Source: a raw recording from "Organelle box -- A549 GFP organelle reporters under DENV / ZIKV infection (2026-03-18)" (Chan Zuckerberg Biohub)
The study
Live human lung adenocarcinoma cells (A549), each well carrying one GFP-tagged organelle marker, were imaged in 3D every 6 h, uninfected or infected with Dengue or Zika virus. The collection allows organelles and cell shape to be compared between conditions. Nobody chose this field for what it shows, so it may be uneventful.

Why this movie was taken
It is one of five uninfected control fields (well B3) for this marker. Left: GFP-tagged VPS35, a marker for retromer/endosomes, as a spinning-disk maximum projection that may not span the whole cell depth; shown with gamma 0.7, and the brightest parts can saturate. Right: label-free phase of the same field, one plane. No channel reports infection. Scale 0.353 µm per pixel. Four frames, at 0, 6, 12 and 18 h after the first; two are black because no cells were in focus, so only two are usable. Cells can move, divide or detach unseen between frames. There is no correction for bleaching, drift or focus. Fields of one well may overlap and are not independent replicates.

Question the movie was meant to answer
In uninfected cells, what do the VPS35 signal, cell shape and cell coverage look like, and do they differ between the usable frames?

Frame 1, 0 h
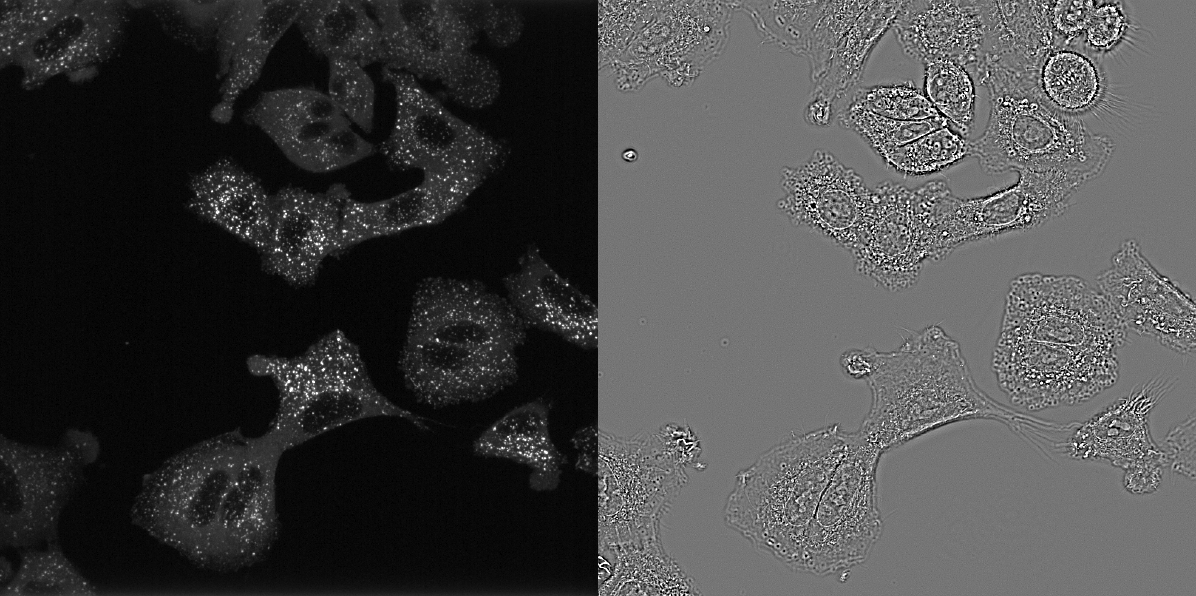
These A549 lung carcinoma cells are running retromer, the coat that rescues membrane proteins from degradation. In other work, VPS35 forms its core with VPS26 and VPS29; Rab7 and the sorting nexin Snx3 recruit it to endosomes, where it sorts cargo toward the Golgi or cell surface [PMC6031384]. GFP-VPS35 should therefore mark both a membrane and a cytosolic pool, and here it does: discrete puncta, presumably retromer-bearing endosomes, sit in a cytosolic haze, while the nuclei are dark. The puncta spread through the cytoplasm, denser beside the nucleus in some cells.

The cells differ strongly. Some carry many bright puncta; a compact group nearby has about the same level of haze but fewer puncta, typically less than half as bright. Total expression alone therefore does not obviously explain the contrast. A smaller membrane-bound fraction, smaller endosomes or a thicker cell partly outside the projected depth could. A bulbous protrusion on one spread cell holds mostly haze, so it is probably cytosol with few endosomes.

The culture is subconfluent, with well-spread islands and roughly half the substrate bare. Thin fibres join neighbours or trail from edges, consistent with attached cells that have moved or retracted. A rounded cell with radiating fibres may be in mitosis or detaching, and two smaller round cells touching each other beside it look like a pair finishing division; no chromosomes are resolved. Paired nuclei elsewhere suggest recent division or binucleate cells. A thin line in phase runs between some of these nuclei and could be a border between daughters.

This uninfected field sets the baseline for judging later changes in endosomes, shape and coverage.

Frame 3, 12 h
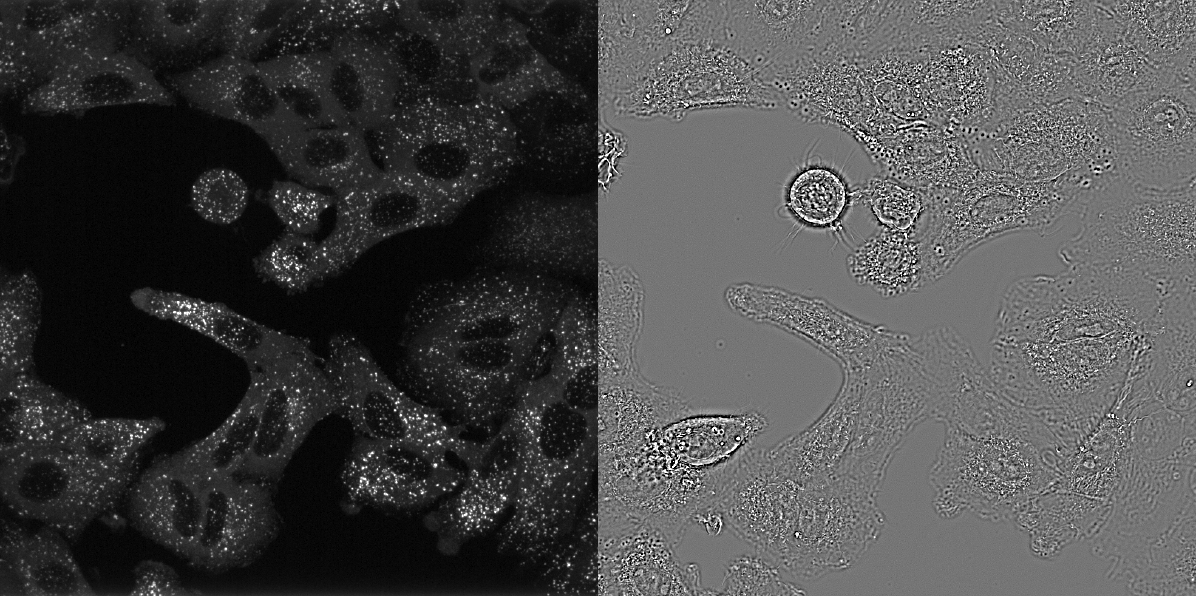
The cells have closed much of the bare substrate, and separate islands now meet in broad sheets around the remaining gaps. Cells cover about 70-80% of the field, up from 40-55%, roughly 1.5 to 1.75 times as much. With the 21 h mean cycle measured for A549 in other work [PMC4964947], division would give about 1.5 times as many cells in 12 h, so it could supply much of this. A rough count of nuclei and round cells rises somewhat less than the area, from 26 to at least 34, so spreading probably adds to division, and migration from outside the field may too.

A broad cell and a second one across the field, apparently the same ones as at 0 h, still each show two nuclei in what looks like shared cytoplasm. Their persistence is compatible with binucleate cells. However, a thin line in phase still separates the nuclei of the broad one and runs past them toward its edge, so two daughters that stayed pressed together are not excluded. The broad cell has widened from about 1,600 to 2,150 µm² and its haze has dimmed, as flattening would predict, with its puncta spread over a larger area.

GFP-VPS35 keeps its punctate and cytosolic pools, so retromer probably remains on endosomes. Puncta per cell area are almost unchanged. Compact cells concentrate bright puncta beside the nucleus, while flatter cells scatter them, suggesting that shape affects the apparent pattern. Dots over nuclei are probably endosomes above or below, merged by projection.

The earlier rounded cell cannot be traced. Another, about 20 µm wide with radiating fibres and peripheral puncta, stands in the gap. Its haze fills the middle without a sharply dark nucleus, which favours mitosis after nuclear envelope breakdown, although cytosol above and below a nucleus could look similar and detachment is not excluded.

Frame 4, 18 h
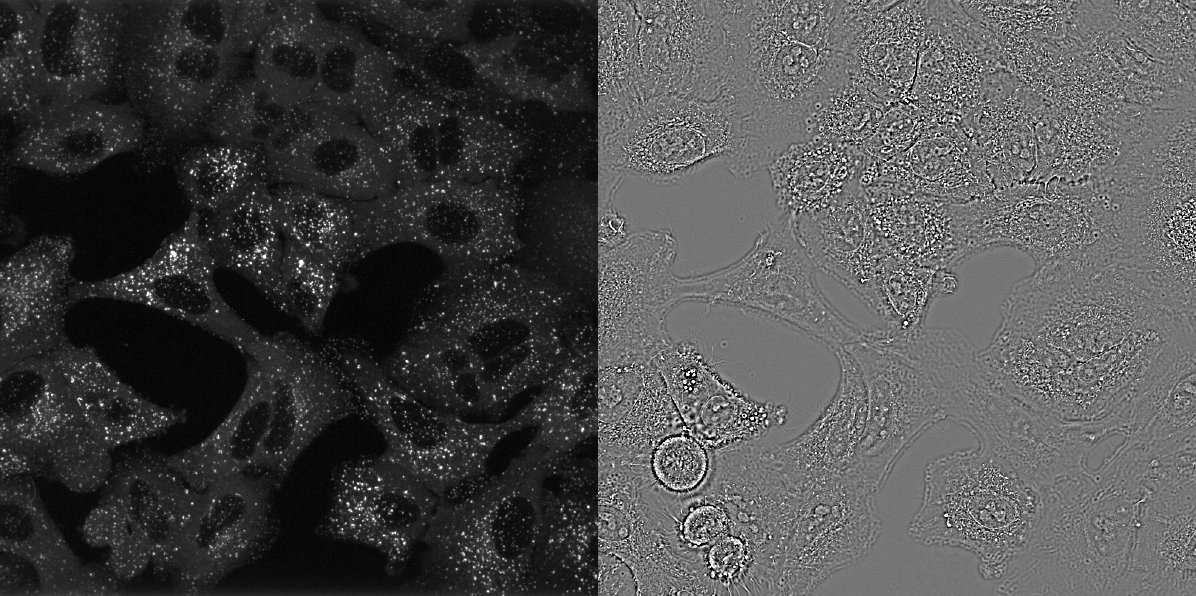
The cells keep closing the bare substrate, now covering about 85-92% of the field. The elongated cell that reached into the gap at 12 h, apparently the same one, is now star-shaped. Its arms meet neighbours on both sides, splitting the gap into smaller, smooth-edged holes. Their concave borders suggest contractile actin strung between adhesions, as seen at concave epithelial edges in other work [PMC10482382], though actin is not labelled.

This cell's blunt tip held cytosolic GFP-VPS35 and few puncta at 12 h. Its brightest puncta still crowd beside the nucleus, so it changed shape without obviously losing retromer endosomes. Across the field, both pools persist, with about the same number of puncta per cell area as at 12 h.

The rounded cell in the gap is gone. Four compact, bright cells now stand where there were two plus the round one, which fits division and respreading better than detachment, but the six-hour gap leaves this unproven. New round cells stand among the spread ones: one large, and two small and touching. GFP-VPS35 shows puncta in haze that fills all three without a dark nucleus, and retraction-like fibres surround the pair. This fits a cell in mitosis and a pair just finishing it, with dying cells less likely but not excluded.

The binucleate reading is weaker. Two nuclei that lay about 11 µm apart at 12 h, beside the touching round pair, are now about 26 µm apart, as expected if they belong to separate cells. The broad cell still holds its two large nuclei, but two smaller nucleus-like shadows have appeared next to them, from small extra nuclei, vacuoles or an overlapping neighbour.

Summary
These A549 cells run retromer, the VPS35-VPS26-VPS29 coat that, in other work, retrieves membrane proteins from endosomes before they are degraded. GFP-VPS35 shows both expected pools at 0, 12 and 18 h: puncta, presumably retromer-bearing endosomes, and diffuse cytosolic haze, with interphase nuclei dark.

At 0 h the cells form separate islands and roughly half of the substrate is bare. By 12 h they have merged into sheets covering about 70-80% of the field, and by 18 h about 85-92%, leaving a few smooth-edged holes. Division could supply much of this, given an A549 cycle of about 21 h [PMC4964947]; spreading and migration probably add to it. Between 12 and 18 h an elongated cell, apparently the same one, becomes star-shaped and bridges the gap while keeping its brightest puncta beside the nucleus. A round cell seen at 12 h is gone at 18 h, when four compact cells stand where there were two plus the round one. That fits division, as do touching round pairs at 0 and 18 h, but no division was seen in progress. The cells thus changed shape and packing while retromer stayed punctate.

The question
The movie answers partly. The background says two frames are usable, but three show cells here, 0, 12 and 18 h, and only 6 h is black. Coverage differs clearly, from sparse islands (0 h) to nearly joined sheets (18 h). Shape also differs: cells broaden and bridge gaps, while at least one is round in every frame. The VPS35 pattern does not differ in kind, being punctate plus cytosolic in all three. Flatter cells scatter their puncta and compact cells crowd them near the nucleus. Puncta per cell area stay nearly constant (about 8.9, 8.5 and 8.4 per 100 µm²) and their typical brightness does not change, so total puncta rise with covered area. Two other fields of this well show the same increase in coverage and little change in puncta. Projection depth, saturation and bleaching could still hide modest changes. Fields of one well cannot represent uninfected cells generally.

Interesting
1. Retromer varies between neighbours. At 0 h, some cells carry dense, bright puncta while a nearby group has the same haze but fewer, dimmer puncta. Expression alone does not obviously explain this; membrane recruitment, endosome size or cell thickness could. The variation is certain, its cause is not. Test: compare total GFP with puncta fraction in full 3D stacks, alongside endogenous VPS35 and Rab7 staining.

2. Some cells may be binucleate, but confidence is low. One broad cell shows two large nuclei at all three times, suggesting failed cytokinesis or fusion. A line between them in phase could be a border between two daughters, and at 18 h two smaller nucleus-like shadows lie beside them. A second pair of nuclei moves from about 11 to 26 µm apart between 12 and 18 h, so they probably belong to two cells. Test: label membrane and DNA, and image every few minutes.

3. Cells bridging gaps have smooth, concave free edges, suggesting actomyosin arcs under tension. The shape is clear, the mechanism is a guess. Test: label actin and myosin, then cut an arc by laser or inhibit myosin, and see whether the edge recoils or closure slows.

